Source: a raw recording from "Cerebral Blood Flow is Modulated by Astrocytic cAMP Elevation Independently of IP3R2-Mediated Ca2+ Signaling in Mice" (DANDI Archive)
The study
Astrocytes wrap the brain's blood vessels. The authors ask whether a rise in astrocyte cAMP changes vessel diameter, and whether that needs calcium release through IP3R2. bPAC, a bacterial enzyme that makes cAMP under blue light, was expressed in mouse cortical astrocytes by AAV.

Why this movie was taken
It is one of many recordings, in awake or anaesthetised mice, with control mice, IP3R2 knockouts, startle and whisker stimulation as comparisons; it was not chosen for what it shows. An awake female bPAC mouse (C57BL/6j, 11 weeks) got a 1 s blue pulse at 18.9-19.9 s. Somatosensory cortex is seen from above with a one-photon macroscope. Pink Flamindo in astrocytes brightens as cAMP rises; vessels are dark, single cells unresolved. Left: fluorescence. Right: smoothed change from the first 18 s (mid-grey none, white brighter, black dimmer; ±18%). The even flash during the pulse is light leak. Blood volume, movement and bleaching also alter brightness; motion and bleaching are uncorrected. 150 frames, 0-119.2 s, about 0.8 s apart, each averaging 4 raw frames; excerpt of a longer recording. Scale not recorded; view may be rotated or mirrored.

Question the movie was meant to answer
Does the astrocyte cAMP signal change after the blue pulse and, if so, when, where and for how long?

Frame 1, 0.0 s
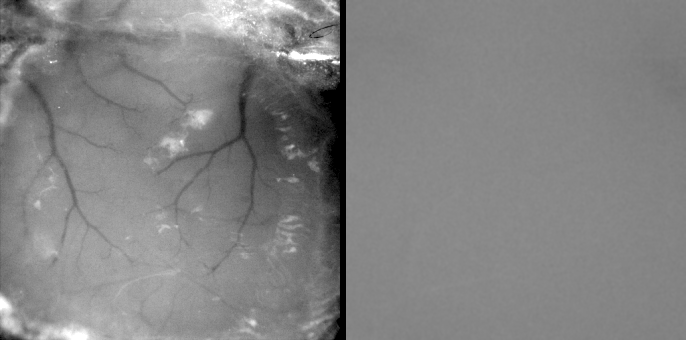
The astrocytes of this awake mouse's somatosensory cortex are at rest, before any optical drive. Their processes fill the tissue between neurons, and their endfeet wrap the vessels, so they are well placed to link neural activity to blood supply. In astrocytes generally, noradrenaline acting on Gs-coupled beta receptors drives adenylyl cyclase to make cAMP, and phosphodiesterases break it down. Here bPAC bypasses the receptors: blue light should make it produce cAMP directly, and its activity is known to outlast the light by seconds. Pink Flamindo reports the balance between synthesis and breakdown, pooled over many unresolved cells.

Branching surface vessels stand out because haemoglobin absorbs light, and the diffuse glow between them comes largely from the reporter, probably with some autofluorescence. Brightness in this raw view also depends on expression and optics, so the bright patches do not mark high cAMP. The change map is almost uniformly mid-grey, so the signal sits close to its own baseline, with no local cAMP rise or fall evident. That does not mean cAMP is absent. The pulse will test whether the cells can raise cAMP above this level, and since an awake animal can also release noradrenaline, timing will matter.

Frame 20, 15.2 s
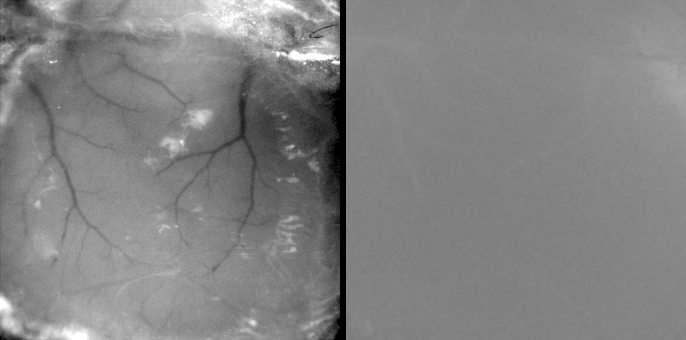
The astrocytes hold their cAMP signal near baseline through these 15 s. The cortex between vessels shows only weak, reversible shifts of up to about 2%, with no sustained climb. The imaging light therefore does not appear to be driving bPAC progressively, although a steady, raised cAMP level would be invisible in a map normalised to this same period.

The vessels are slightly less steady: their branches stand out faintly brighter at 8.0 s, turn faintly dark by 12.0 s as the tissue also dims, and are faintly bright again by 14.4-15.2 s. Because blood absorbs light, this could reflect small swings in vessel calibre or blood content, such as the slow vasomotion known in awake cortex, but slight tissue movement could also do it. It is too weak and brief to call a vascular event.

A patch at the window margin brightens from 13.6 s, peaks near 14.4 s and is already easing at 15.2 s. It precedes the blue pulse, so bPAC photoactivation cannot explain it. Its place at a steep brightness edge, and a very small sideways shift of the image at the same moment, favour movement of the awake mouse over a local cAMP rise.

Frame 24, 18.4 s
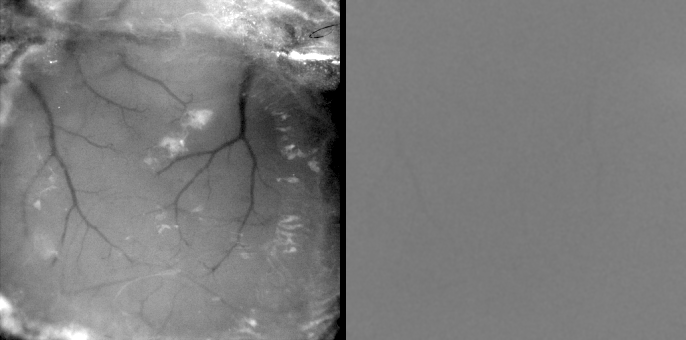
The astrocytes reach the end of the pre-pulse period with their cAMP signal still at baseline. At 18.4 s the cortex between vessels is near mid-grey and carries no trace of the light-leak flash, so this is the last state before bPAC is driven.

The vessels complete a small swing: their main branches are faintly bright until 16.8 s, lose contrast by 17.6 s and are faintly dark at 18.4 s. Darkening would fit slightly more light-absorbing blood, through mild dilation or refilling, as in spontaneous vasomotion of awake cortex, though a small tissue shift could look the same. Either way the sign flips within about two seconds without any optical drive, so later vessel changes must exceed this or last longer to be credited to cAMP.

The patch at the window margin fades over the same seconds. The cortex beside it carries only a faint lift of about 1%, which fades with it. Its quick reversal further supports movement over a local cAMP rise.

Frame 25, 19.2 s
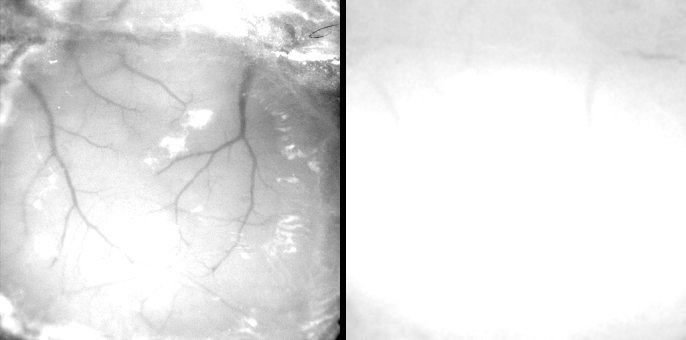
The astrocytes are now receiving the blue pulse, so bPAC should be absorbing photons through its flavin-binding domain and starting to convert ATP to cAMP. This frame cannot show that happening. The whole cortex jumps past the top of the change map within one frame, and the non-neural window margins brighten too, as expected from light leak rather than from cAMP building up inside cells.

The added light is strongest around the distal branches between the two main vessel trees and weaker toward the margins. If this reflects the blue beam, astrocytes there probably receive the largest dose, so any later cAMP rise could be graded the same way.

The large vessel trunks gain proportionally less than nearby tissue, probably because haemoglobin absorbs blue light strongly, so this is not evidence of dilation. The test comes after the light ends: leak should vanish at once, whereas cAMP should outlast it.

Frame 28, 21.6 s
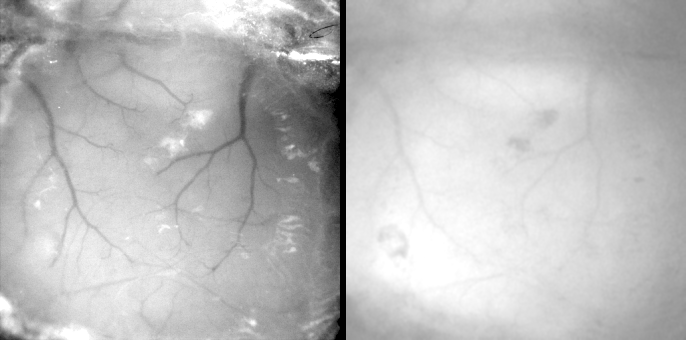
The astrocytes now carry a Pink Flamindo signal that outlasts the pulse, as expected if bPAC raised their cAMP. The excess at 20.0 s still includes leak, but at 20.8 and 21.6 s, after light-off, most of the cortex sits about 8-18% above baseline. In a control mouse given the same pulse, the signal is back within about 0.5% of baseline by 20.8 s, so neither leftover light nor blue-induced switching of the reporter readily explains this. In cultured cells too, blue light alone barely changes Pink Flamindo unless bPAC is present [PMC5544736].

The signal is strongest around the distal branches of one vessel tree and weak toward the opposite edge. Because this differs from the centred flash, uneven bPAC or reporter expression probably shapes the response along with light dose. The upper margin also stays raised, at about half the strongest level, perhaps partly through scattered light from the cortex. The signal eases slightly by 21.6 s, so no further climb is visible.

The vessels brighten less than surrounding tissue, and their outlines sharpen by 21.6 s. They contain no astrocytes, so contrast alone could explain this; added blood is possible, but dilation is not established.

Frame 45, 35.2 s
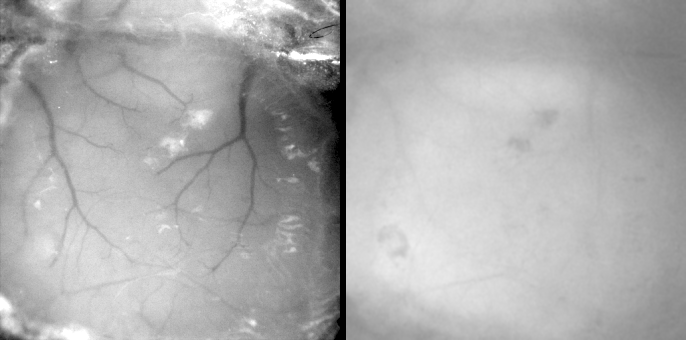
The astrocytes keep a raised Pink Flamindo signal across most of the cortex 15 s after light-off, but it is now declining. It brightens again by 24.0-24.8 s, so the slight easing at 21.6 s was not the start of a steady fall. Averaged over the central cortex it then drops from about 15% to 12% by 27.2 s, rebounds slightly by 28.8 s, and falls unevenly to about 11% at 35.2 s. The early shelf fits bPAC that keeps making cAMP for seconds in the dark; its activity is known to fade with a time constant near 10 s [PMC8522238]. Phosphodiesterases are probably now overtaking synthesis, and bleaching may add slightly to the fall.

The vessels fade in the change map at 24.0 s, darken again at 26.4 s, then lose most of their contrast. Tissue is brightest when they fade, so changing blood absorption probably rides on the cAMP signal, although movement could contribute. Those reversals resemble the pre-pulse swings. From about 24 s, though, the thick trunk of the tree on the weakly responding side looks about 5% wider than before the pulse, while the other trunk does not. That could be mild dilation, but it is far below a pixel at each edge.

The intrinsically bright patches respond less, probably because non-reporter fluorescence dilutes their fractional change.

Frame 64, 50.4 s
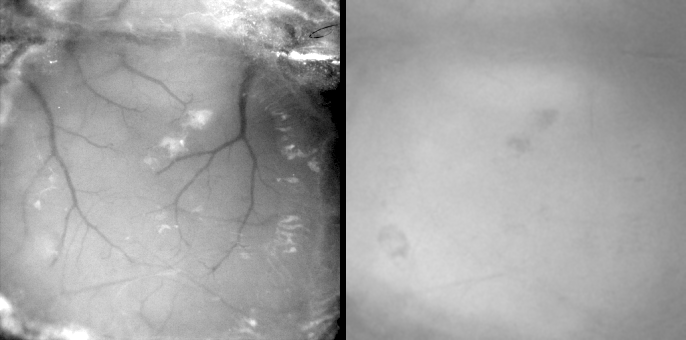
The astrocytes are slowly losing their Pink Flamindo signal, yet about 30 s after light-off most of the cortex is still clearly above baseline. The signal lifts by about 2% at 36.8 s, steps down by 39-40 s and then eases more gently to about 9% by 50.4 s, with a small rebound near 43.2 s. In other work bPAC activity fades in the dark with a time constant of about 10 s [PMC8522238], so synthesis is probably now low and phosphodiesterases dominate. Slow cAMP clearance is the likeliest source of the long tail; bleaching may exaggerate the fall but cannot create the remaining excess.

The cells around the distal branches of the strongest-responding vessel tree remain brightest, while the opposite edge nears baseline. The pattern fades in place without spreading, consistent with local differences in the initial drive.

The vessels turn faintly dark at 40.0 s as tissue dims, then lose contrast by 43.2 s, a brief swing that again fits fluctuating blood content or movement. The thick trunk on the weakly responding side stays about 6-7% wider than before the pulse, which is slower than those swings; the other trunk and a finer branch show little or no lasting change, so a general dilation is not established.

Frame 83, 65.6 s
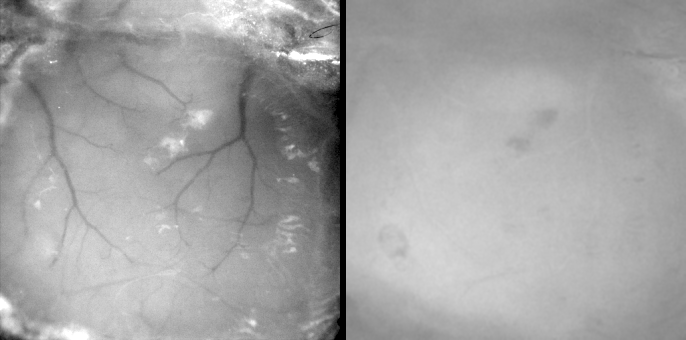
The astrocytes keep a raised Pink Flamindo signal about 46 s after light-off. The cortex lifts slightly at 55.2 s, dims to about half of its early post-pulse level by 60 s, then regains over 2% by 64.0 s and eases a little by 65.6 s, with the same graded pattern. The net change since 50.4 s is therefore almost nil, but the rebound is fast and broad. That fits an added optical or blood change better than new cAMP synthesis, so it probably hides a clearance that is still going on.

The vessel tree nearer the opposite edge turns from faintly dark at 60.8 s to bright along its trunk and branches at 63.2 s, then fades by 65.6 s. The margin patch beside it brightens from 62.4 s and is still rising at 65.6 s. This pairing also occurred at 13.6-15.2 s, before any blue light, so it probably reflects movement or an arousal-linked dip in blood content rather than a delayed cAMP effect. Less absorbing blood could also explain the tissue rebound.

The same tree's trunk remains about 7% wider than before the pulse, its largest value so far, with both edges displaced outward. This could be a slow dilation, but it is seen in one trunk only and the change is about half a pixel.

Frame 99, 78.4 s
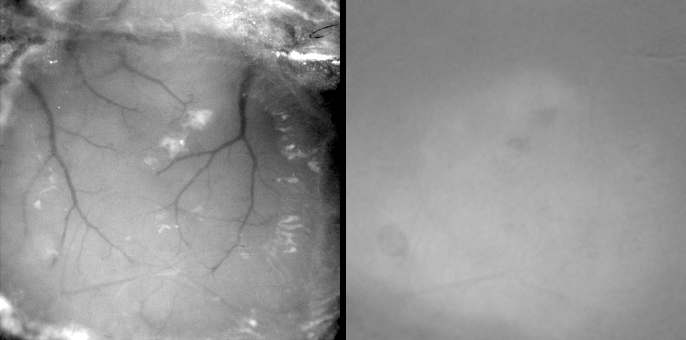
The astrocytes resume losing their Pink Flamindo signal. The cortex first completes the lift that began near 62 s, peaking almost uniformly at 67.2 s, then dims distinctly by 69.6 s and more gently to 78.4 s. About 58 s after light-off, central and lower cortex remains roughly 6-8% above baseline, while the upper margin is close to it.

Phosphodiesterases are probably still clearing cAMP, but a fall of nearly 4% within about 2.5 s is hard to explain by clearance alone. The margin patch peaks and falls at the same moments as the tissue, and the strongest tree's branches turn faintly dark at 68.0 s, so movement or a rebound in blood content probably makes this hump, and bleaching adds a slow downward drift.

The loss is greatest beside the upper part of that tree, leaving the residue more central. The pattern now fades unevenly, with no sign of spread. The residue lies nearer to where the blue flash was strongest, so a larger dose may have left a longer tail; local differences in clearance or blood could also do this. The widened trunk of the other tree narrows toward its earlier size.

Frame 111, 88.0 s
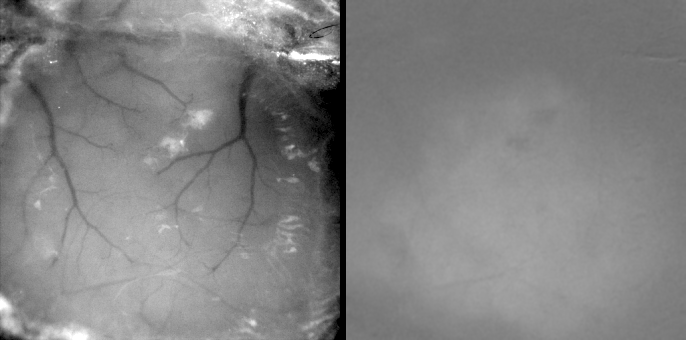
The astrocytes lose more of their Pink Flamindo signal, about 68 s after light-off, although central and lower cortex still sits modestly above baseline, by about 4%. The signal declines little until 83.2 s, dips by 84.8 s, partly recovers at 86.4 s and dips again by 88.0 s. Phosphodiesterases are probably still clearing cAMP, but they cannot explain the reversals.

The vessel trunks turn faintly bright around 83.2-86.4 s, then lose that contrast at 88.0 s as the tissue dims, so fluctuating blood absorption or movement probably adds these steps. They come and go like the pre-pulse swings. The one trunk that looked wider after the pulse is now only 2-4% wider, too little to call dilation here.

The upper margin now appears slightly below baseline. Bleaching or more blood is likelier than cAMP falling below rest, and either could make the remaining cAMP signal look smaller.

The cells around the first-strongest tree lose most, and the weakly responding patch among its branches nearly merges with its surroundings, as expected if that patch was diluted by non-reporter fluorescence.

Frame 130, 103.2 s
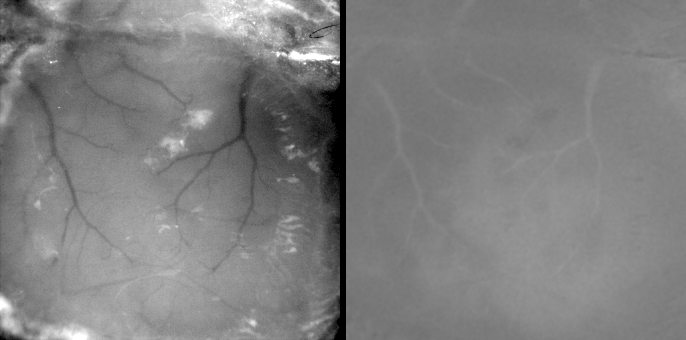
The astrocytes have now lost most of their Pink Flamindo signal, about 83 s after light-off. After a slight recovery at 89.6-90.4 s, the cortex dims by 92.0 s, lifts again at 93.6-94.4 s, dims by 98.4 s and then changes little overall. A faint excess of about 2% remains in the central and lower cortex, while tissue around the tree that first responded most strongly is at or just below baseline. Phosphodiesterases have probably removed most of the extra cAMP; bleaching also contributes and blurs the endpoint.

The vessels of both trees turn faintly bright by 92.8-96.0 s, nearly lose contrast at 98.4 s, then brighten along trunks and branches by 103.2 s, more strongly than in the pre-pulse swings. Less absorbing blood would fit, but the trunks do not look narrower than before the pulse, so constriction is not supported. The margin patch brightens at 92.8-94.4 s and again from 100.8 s, so movement, a focus shift or arousal remains plausible, and an awake control mouse given the same pulse shows brief vessel brightening of similar size. A delayed cAMP effect is not established.

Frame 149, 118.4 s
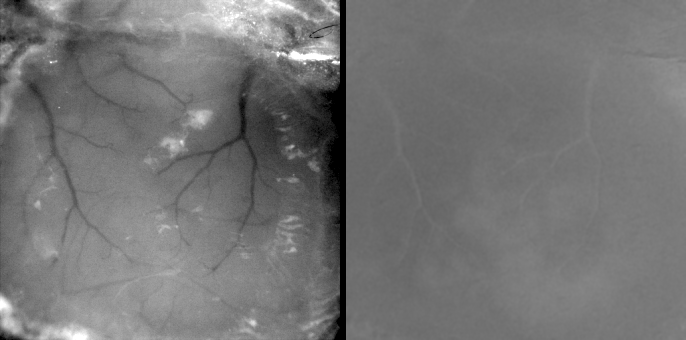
The astrocytes have lost nearly all of the Pink Flamindo excess by about 98 s after light-off. The cortex holds nearly level until about 112 s, then dims more clearly. By 118.4 s the lower central area that held the last excess is about at or just below baseline, and the upper cortex is clearly below it, by 2-3%. Phosphodiesterases have probably returned cAMP close to rest. Uncorrected bleaching is the likeliest cause of the undershoot, since a control mouse without a cAMP response also drifts about 2% below baseline by this time. The lower central area still exceeds its surroundings, so a small cAMP residue may persist beneath that drift, although uneven bleaching could leave the same pattern.

The vessels nearly lose contrast at 104.8 s, then stay faintly bright from about 108 to 118.4 s, longer than in the pre-pulse swings. Less absorbing blood would fit, but the trunks show no clear narrowing, so constriction is not supported. Bleaching of surrounding tissue could add contrast, and the margin patch stays slightly bright, so movement remains possible; a cAMP-driven vascular response is not established.

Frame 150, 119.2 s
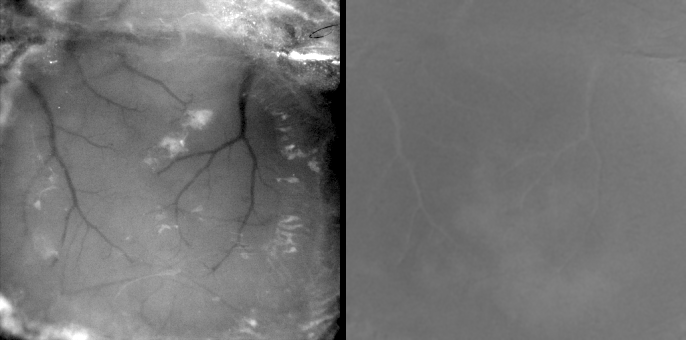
The astrocytes do not visibly change their Pink Flamindo signal in this last 0.8 s. The lower central cortex stays about at baseline and slightly above its surroundings, and the upper cortex stays below. The vessels remain faintly bright, a state that changes no more than earlier flicker.

Across the movie, the astrocytes' signal rises by the first frames after light-off, over most of the cortex and strongest around one tree's distal branches. It falls to half in about 40 s and nearly to rest over roughly 80-100 s, unevenly and without spreading. This fits a brief burst of bPAC synthesis, followed by slower clearance, probably by phosphodiesterases. A control mouse given the same pulse shows no lasting excess, so reporter photoswitching is an unlikely source of the step or tail, while bleaching still hides the true endpoint. Vessel brightness fluctuated before and after the pulse. One trunk looked up to about 7% wider for tens of seconds, but the other did not clearly follow, so this recording alone does not establish that astrocyte cAMP changed vessel diameter.

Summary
Astrocytes set their cAMP by balancing synthesis against phosphodiesterase breakdown. Here bPAC adds a brief, light-driven source of synthesis, and Pink Flamindo reports the balance pooled over many cells. Until 18.4 s the signal stays within about 2% of baseline while vessel contrast makes small, reversible swings. The rise at 19.2 s is dominated by light leak. By 20.8-21.6 s, after light-off, most of the cortex remains about 8-18% above baseline, most strongly around one tree's distal branches.

The signal holds on a shelf until about 25 s, drops quickly to 27.2 s, then declines in steps and rebounds. In central cortex it reaches half of its early post-pulse level near 60 s, is modest and mainly central at 88.0 s, and is about at or below baseline by 118.4-119.2 s. This fits brief synthesis followed by slow clearance, probably by phosphodiesterases as bPAC relaxes. The response fades unevenly without visible spread. Vessel contrast fluctuates throughout and stays faintly bright late. One trunk looks up to about 7% wider between about 24 and 68 s, but the other does not clearly follow, so a dilation is only a candidate.

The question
Yes: the astrocyte signal rises after the pulse. Leak hides the onset, but the rise is present by 20.8-21.6 s, across most of the cortex and weakest toward the opposite edge of the window. It is high to about 25 s, halved about 40 s after the pulse, modest at 88.0 s and nearly gone by about 100-118 s, so it lasts roughly 80-100 s.

The movie answers most of this. The presence and broad location of a lasting signal are clear, with 18.4 s as the reference. Its attribution to cAMP is well supported: a control mouse given the same pulse is back at baseline by 20.8 s, and blue light alone barely changes Pink Flamindo in cultured cells [PMC5544736]. The exact onset is hidden by leak. The exact end is hidden by blood and by bleaching, since the control also drifts about 2% below baseline by the end.

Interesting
1. The early response is strongest beside one vessel tree, unlike the more centred flash, and that area later loses its excess before the lower central cortex, where the flash was brightest. A second awake recording from the same mouse shows much the same pattern. Expression may set the early amplitude, while light dose or phosphodiesterase activity sets the tail. The pattern is fairly certain, the cause is not. Mapping expression and repeating with a phosphodiesterase inhibitor would help.

2. The decline is stepwise, with a hump at 62-69 s and reversals at 84.8-88.0 s. Rapid tissue swings tend to go with vessel contrast, before the pulse, after it and in the control, and the hump coincides with brightening of the margin patch. Blood content or movement is therefore likelier than arousal-linked noradrenaline, since a brief startle rarely raised cortical astrocyte cAMP in other work [PMC6981284]. A reflectance or isosbestic channel with locomotion tracking would separate these.

3. One thick trunk appears 5-7% wider for tens of seconds, with both edges moving outward. It also looks wider in the second awake recording of this mouse, but not in an anaesthetised one with a shorter pulse, nor does a trunk in the control. The shift is about half a pixel, so confidence is low. The late vessel brightening comes without clear narrowing, which argues against constriction. Motion-corrected two-photon diameter measurements in repeated trials, against bPAC-free mice, would test both.

